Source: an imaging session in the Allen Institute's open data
# A motor cortex neuron that could win before the task began

For fifteen minutes, one neuron in the motor cortex of a mouse controlled a water spout. When the task was made harder, performance slumped and then recovered, and the experimenter noted "nice learning". The obvious reading is that reward taught the cell to fire more than it used to.

The three minutes of rest before the task say otherwise. With nothing to earn, the cell was already bursting enough to win about nine trials in ten under the harder rule. It grew quieter during the slump, and its recovery only brought it back to about where it had started. What distinguished the final trials was timing: bursts of ordinary size arrived just as the trial opened, as they had in the first, easy trials. Around this cell, neighbours fired with licking or paused for it, and one stayed on for many seconds during long waits for water.

## The circuit and the experiment

Layer 2/3 of motor cortex is a network of excitatory pyramidal cells and inhibitory interneurons. It combines sensory, thalamic and frontal input and passes the result to the deeper layers that address the brainstem and spinal cord. Normally no single cell there decides whether an action succeeds. A brain–computer interface changes that by tying reward to one chosen cell, the conditioned neuron.

In other mice performing this task, the conditioned neuron raised its activity within tens of trials, and more than most of its neighbours did. Local connections changed too, especially those involving cells active before the trial began (Daie and colleagues, 2026, bioRxiv preprint, doi 10.64898/2026.03.03.709199).

This session comes from a six-month-old, head-fixed female, imaged about 100 µm deep in primary motor cortex. She carried the light-gated channel ChRmine and a calcium indicator in cells marked by the glutamate transporter gene Slc17a6. A virus added the indicator jGCaMP8s to neurons of any type, so the recorded cells need not all be excitatory. Her earlier training is not documented.

On each trial the spout withdrew, a tone sounded, and the conditioned neuron had 10 seconds to bring the spout about 6 mm closer. Above a threshold, the brighter the cell, the faster the spout moved. A lick then released water. The mouse won 80 of 96 complete trials. At trial 13 the gain, meaning spout speed per unit of fluorescence, was cut to 42% of its starting value.

Twenty hand-picked cells were followed through rest and task. Later, 240 cell outlines were watched while a laser stimulated small targets. "Activity" below is fluorescence above a cell's baseline, in percent. A "burst" is an episode in which fluorescence at least doubled, and probably stands for a volley of spikes. All measurements come from this one session.

## The conditioned neuron

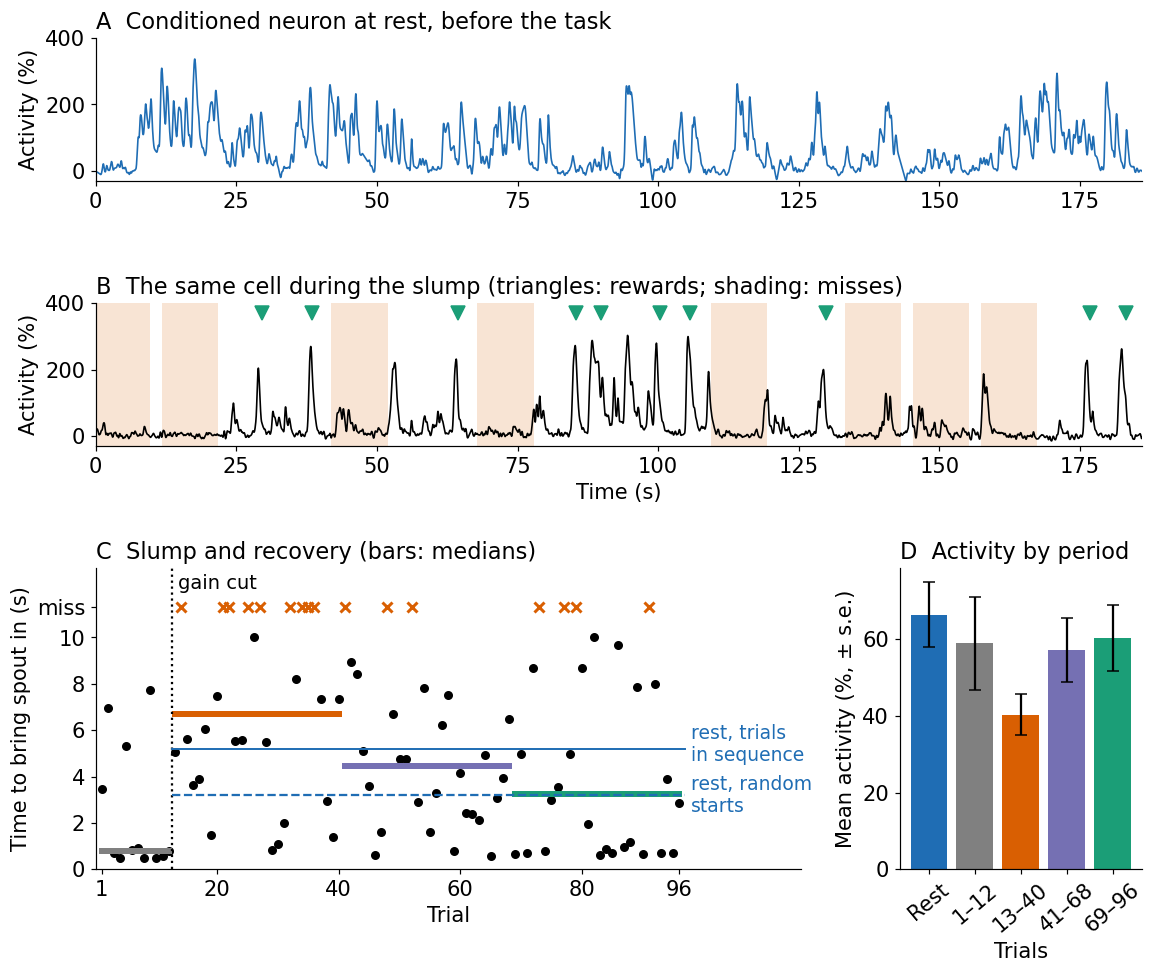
### 1. The resting cell already met the harder rule

At rest the conditioned neuron burst about 12 times a minute (panel A). During the task it burst 8 to 10 times a minute. Its mean activity was 65% at rest, after discounting a slightly brighter resting baseline, and 51% over the task.

The spout obeyed the cell so closely that fluorescence alone predicted the outcome of 93% of the harder trials. One can therefore ask what the resting activity would have earned. Replayed through the harder rule from random starting points, it wins 89% of imaginary trials in a median of 3.2 seconds. Played as a sequence of about 16 trials, with the rig waiting for quiet after each win as it really did, it wins 88% in 5.2 seconds. The performing mouse did about as well: 81% of the harder trials, in a median of 5.0 seconds.

This is partly by design, since in this task experimenters normally pick an active cell and scale the rule to its resting fluorescence. Three minutes is also a short sample. The quieter second half of the rest period would still have won 85% of trials, but during the later stimulation, again with no task, the cell averaged only 33% and would have won about half.

A high success rate is thus no evidence, by itself, that this cell was under deliberate control. Whatever drove it before the task supplied enough bursts, and one good burst was nearly enough for a reward: typically about three quarters of the spout's journey happened in the final second.

### 2. When the task got harder, the cell first did less

The first 12 trials were all won, in a median of 0.8 seconds. Over the 28 trials after the gain cut, the mouse won 19 and the median time rose to 6.7 seconds, counting misses as slowest (panel C). The rule explains only part of this. The cell's opening activity, replayed under the harder rule, would have won 11 of 12 trials in a median of 3.6 seconds. But the cell did not keep up that activity. Its mean fell from 58%, measured over only 78 seconds, to 39%, with long silences between bursts (panels B and D).

It then recovered. In the next two sets of 28 trials the mouse won 25 and 24, median times fell to 4.4 and 3.3 seconds, and mean activity returned to 56% and 59%. The speeding-up across the harder trials was reliable (rank correlation with trial number −0.30, p about 0.01). The cell's baseline brightness stayed within 4% throughout, so drift does not explain it.

The bursts did not grow. Their median peak was about 200% during the slump and 180% at the end. The recovery was selective, but not private to the conditioned neuron: 12 of the other 19 cells lost activity, while three gained slightly more than it did, relative to their usual fluctuations.

A plausible mechanism for the slump is a loop through behaviour. Rarer rewards mean less drinking and less engagement, which withdraws input from the cell and makes rewards rarer still. The recovery could be learning, renewed engagement, or both. This session cannot separate them.

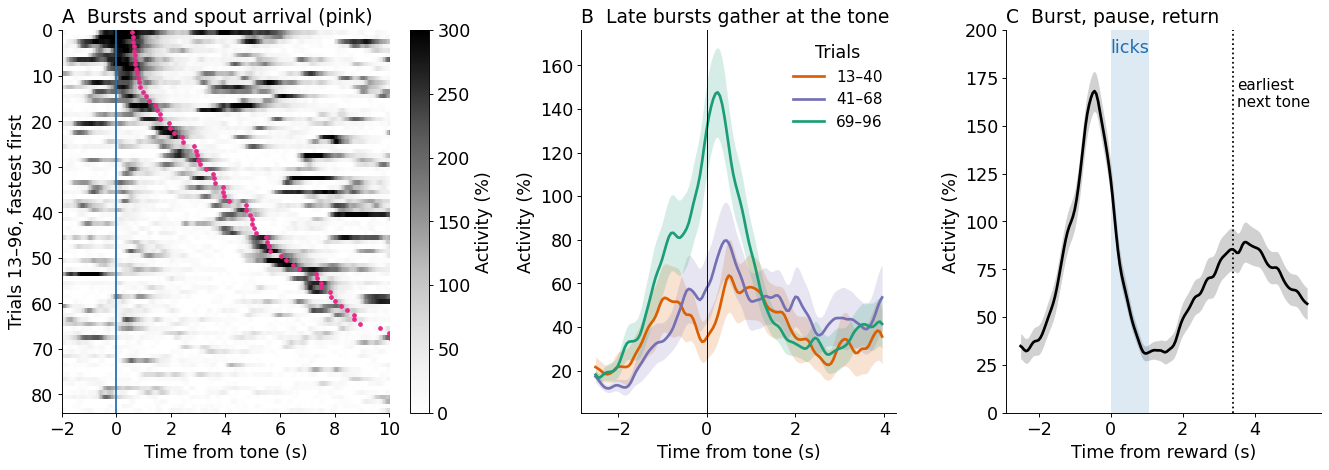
### 3. The fastest wins came from bursts that met the tone

On slow trials the cell sat nearly silent for seconds and then burst, bringing the spout in (panel A). On many fast trials it was already firing when the trial opened. Under the harder rule, 20 trials began with the cell averaging at least twice its baseline brightness over the preceding second. Nineteen were won, and the median time was 1.1 seconds. Of the other 64, 49 were won, and the median was 5.6 seconds. This advantage is partly mechanical, since a cell that is already bright moves the spout at once.

The notable change is how often the cell was active at the right moment. Activity in the first second after the tone rose from 52% to 68% to 119% across the three sets of harder trials (panel B; trend p = 0.002). In the last set, that was twice the cell's activity at arbitrary moments. Wins in under 1.5 seconds numbered 4, 3 and then 11 of 28. The same late activity would have given such a quick win on only 17% of randomly timed trials, against the 39% achieved. Trials without a head start showed no reliable improvement.

Two sources of input probably add up here. One precedes any signal and might reflect expectation, or simply a return of activity after drinking. The other is a response to the opening of the trial. Six of the 20 cells, including the conditioned neuron, brightened then, some beginning as the spout withdrew and before the tone. When the conditioned neuron had been quiet, the opening raised it by 44 percentage points on average, against 18 after comparable quiet moments elsewhere.

This differs from the typical conditioned neuron of Daie and colleagues, which gained activity just before reward and changed little around the start of the trial. Nor was early activity new here. In the 12 easy trials, first-second activity was already 94%. The cell seems to have regained a pattern it had lost.

### 4. Bursts clustered at rest but mostly came singly in the task

At rest, 20 of 37 bursts were followed by another within 1.5 seconds, where chance would give about three in ten. In the task only 22 of 134 were, close to chance for that burst rate. The cell had stopped clustering its bursts, with or without water: quick repeats followed 12% of rewarded bursts and 20% of unrewarded ones.

Around a reward its average activity traced a cycle (panel C). It peaked about 0.45 seconds before the water, as expected of the cell that moved the spout, and sank to 32% as the roughly one-second bout of licking ended. It climbed back to 69% between 2.2 and 3.2 seconds after reward, before any new trial signal. That return came from a minority of rewards. A fresh burst began 2 to 4 seconds after 45% of them, compared with 29% of arbitrary two-second windows.

This cycle happened to suit the apparatus. The rig waited for the cell to fall quiet before ending a rewarded trial, but it first checked just over a second after the water, in the trough. The next tone could come 3.4 seconds after the water, on top of the returning activity. Of 26 wins faster than 1.5 seconds, 25 followed a rewarded trial. Most trials followed a reward anyway, however, and that excess is not statistically secure.

One guess is that in the task the burst belongs to a brief action, such as a postural adjustment before licking, whereas at rest the cell follows longer spells of fidgeting or arousal. Body movements were not measured here.

## The neighbours

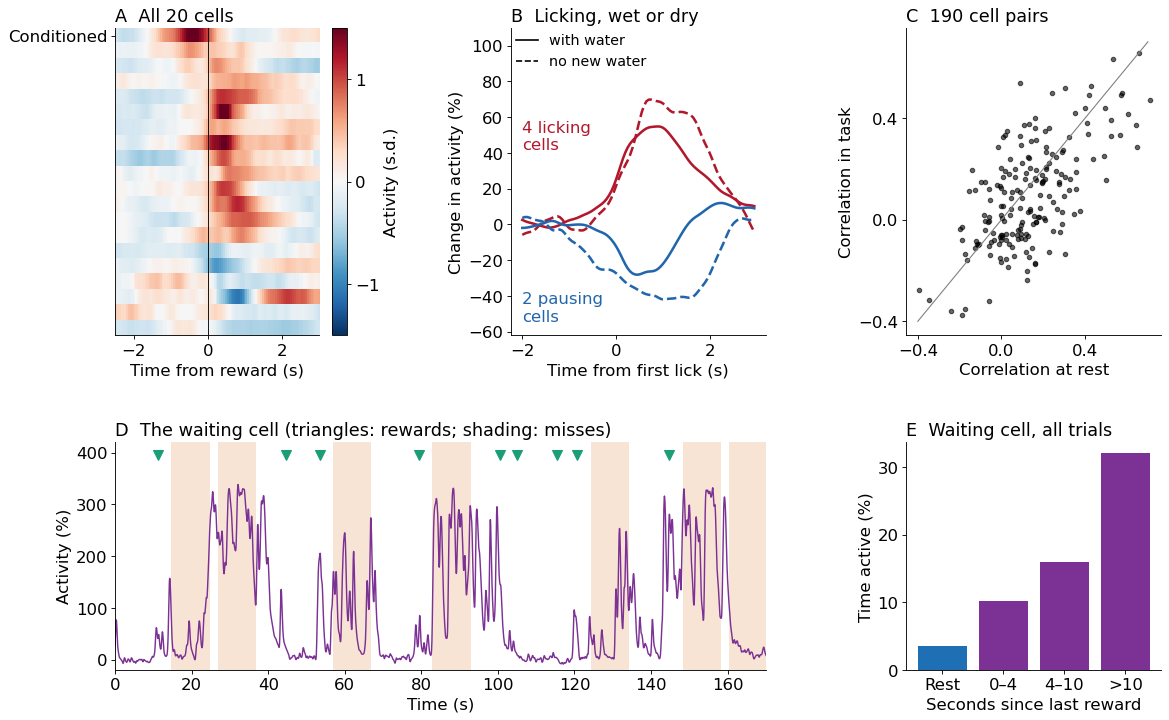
### 5. Most neighbours followed licking, in groups already present at rest

Seventeen of the 19 other cells changed reliably in the second after reward: 13 rose and 4 fell (panel A). The conditioned neuron peaked beforehand, as the rule required. Seven others also rose in that earlier window, but by at most 38 percentage points against its 110.

The response after reward looks more like movement than a signal of water. Four closely coupled cells, called licking cells here, rose by 51 points during rewarded licking and by 57 during ten bouts that released no new water. Two cells that were otherwise almost continuously active paused in both cases (panel B). Across the neighbours, the patterns for wet and dry licking correlated at 0.80. The cells could be following the tongue, the jaw or any body movement that goes with them.

These groups predated the task. The licking cells correlated with one another at 0.49 at rest and 0.53 during the task, and were opposed to the pausing cells in both (−0.19 and −0.29). Over all 190 pairs, resting correlations predicted task correlations at 0.64 (panel C), a value that shuffled cell identities never approached. Preserved correlations during rapid learning are familiar from other studies, as Daie and colleagues review. Stable shared inputs and local wiring are the likely cause. The pausing cells might be interneurons, given their sustained activity, but nothing here identifies them.

Licking did shift the brain slightly. Motion, logged about once a second, accounted for at most 21% of any cell's variance and 3% of the conditioned neuron's, and the groups survived its removal. Stray light from surrounding tissue may contribute to the smaller rises, but cannot easily make cells move in opposite directions.

One apparent partnership failed such scrutiny. A twenty-first outline tracked the conditioned neuron better than any other, but it also shared that cell's instant-to-instant measurement noise, a sign that the two outlines overlapped. It is not counted among the 20.

### 6. One cell was most active during long waits for water

One neighbour, the waiting cell, ran against the rest. It produced long plateaus, twice lasting almost 18 seconds, that could continue through the end of one failed trial and into the next (panel D). It was above twice its baseline for 4% of the rest period, 10% of the first four seconds after a reward, and 32% of the time once ten seconds had passed without one (panel E). Its mean activity was highest during the slump, at 72%, and halved by the final trials.

This was more than a coincidence of two slow trends. The contrast appeared within each set of harder trials, and even in the last the cell was on for 7% of the time just after a reward and 23% after ten seconds. No other cell of the 20 showed so clear a preference for long waits.

Yet it was neither a timer nor a simple failure detector. It did not climb steadily within a wait, and in 8 of the 24 waits lasting over 12 seconds it was essentially off from the tenth second onward. It gave no reliable response when time ran out, and did not distinguish upcoming misses from slow wins. It also rose briefly before rewards. Nor did it seem to hold the conditioned neuron down: during a wait, that cell burst within the next two seconds 24% of the time when the waiting cell was on and 27% when it was off.

The plateaus probably reflect a sustained state that tends to accompany long waits, such as a held posture, effort or expectation. Which of these it is remains a guess, and it rests on one cell.

## Driving the cell with light

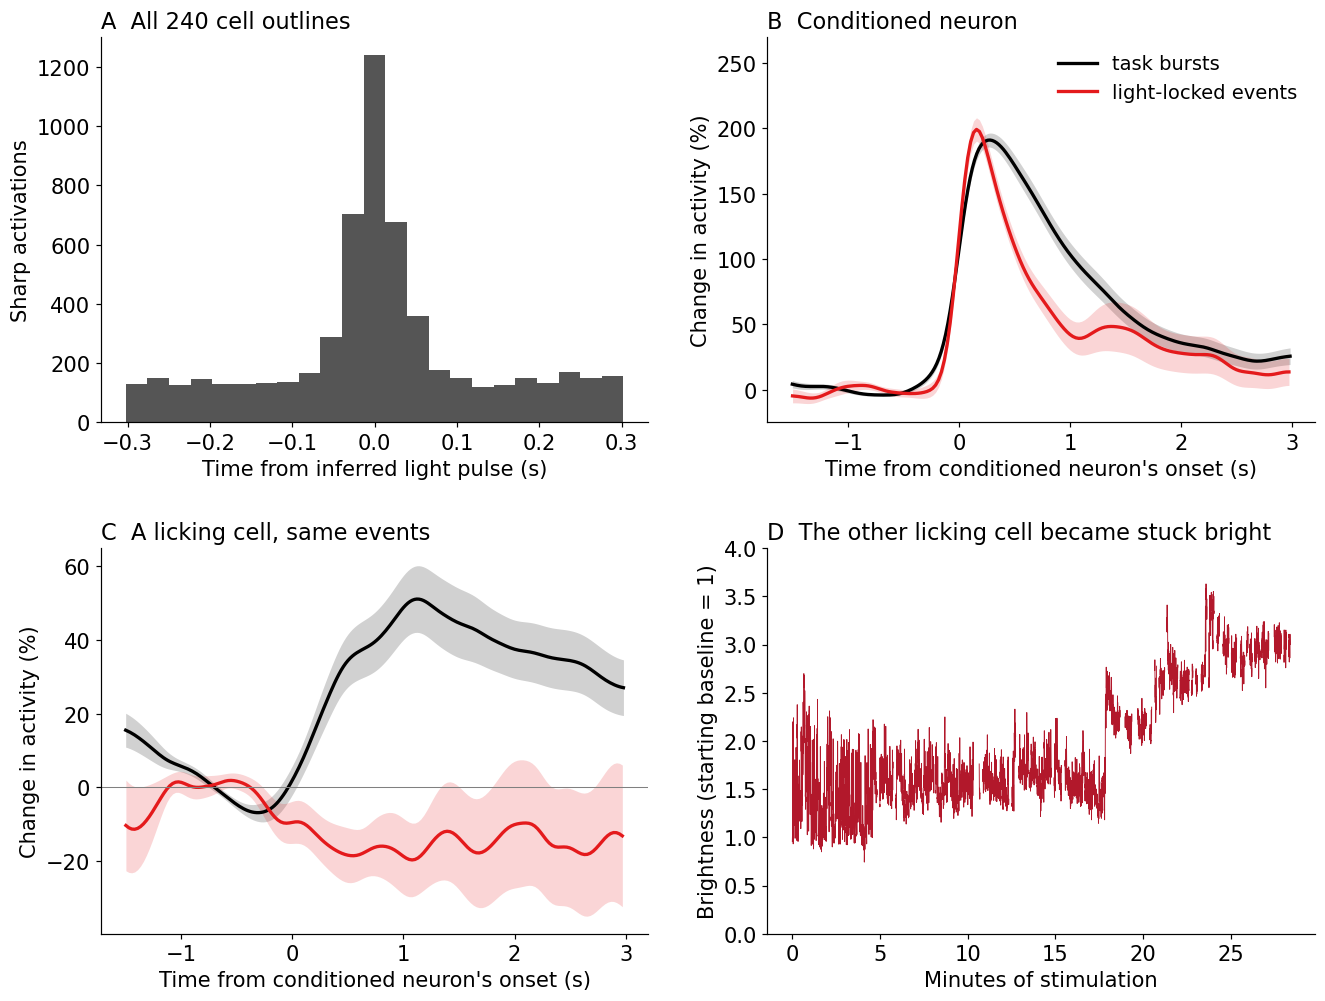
### 7. A burst outside the task did not recruit the licking cells

During the task, the licking cells followed the conditioned neuron by about one second. That could suggest a local chain in which one cell starts the others. The main run of stimulation, begun 23 minutes after the task, offered a partial test.

The laser fired about every 0.6 seconds, 2,766 times in all. Pulse times had to be inferred from the rhythm they imposed on the population, and the target of each pulse is unknown. Even so, the effect was plain. Sharp activations were about five times more frequent around pulses than between them (panel A), with each cell judged against pulse times taken from other cells. Of the 240 outlines, 142 were reliably driven, including the conditioned neuron. The average pulse strongly activated only about one outline.

The conditioned neuron made 24 large events locked to the light, about a quarter of them probably coincidences. They were comparable in height to its large task bursts, with median peaks near 230%, but briefer, lasting 0.6 against 0.9 seconds at half height (panel B). Natural bursts therefore probably ride on input that lasts some hundreds of milliseconds.

Two of the licking cells were also recorded during stimulation. One rose by 45 ± 9 percentage points after task bursts, but changed by −15 ± 13 after the light-locked events (panel C; means and standard errors). The other could not serve as a test. Its baseline climbed in steps to nearly three times its starting brightness while its fluctuations shrank (panel D). Six other outlines also more than doubled their baselines, which suggests calcium overload, perhaps from injury by the laser.

Natural bursts point the same way. The four licking cells did not rise at all after bursts at rest. In the task they rose by 41 points after rewarded bursts and by 40 after bursts at least three seconds from any reward. Even the seven such bursts that did not move the spout were followed by a rise, an imprecise 34 ± 17 points.

The simplest account is that the sequence runs through behaviour: in the task, a burst is followed by an attempt to lick, and the licking cells fire with that. The mouse may be sensing the spout's approach, or burst and lick may be two parts of one action. A weak synaptic link, or one that works only during the task, is not excluded.

## What the session adds

Here a circuit met a harder demand with bursts and cell groups it already had. The conditioned neuron lost activity, regained it, and ended by concentrating it at the start of the trial. Whether synapses changed is unknown, because the circuit was probed with light only afterwards. Measured from the slump onward, this looks like a neuron learning to fire more. Measured from rest, it looks like a neuron returning to its earlier output at a more useful moment.

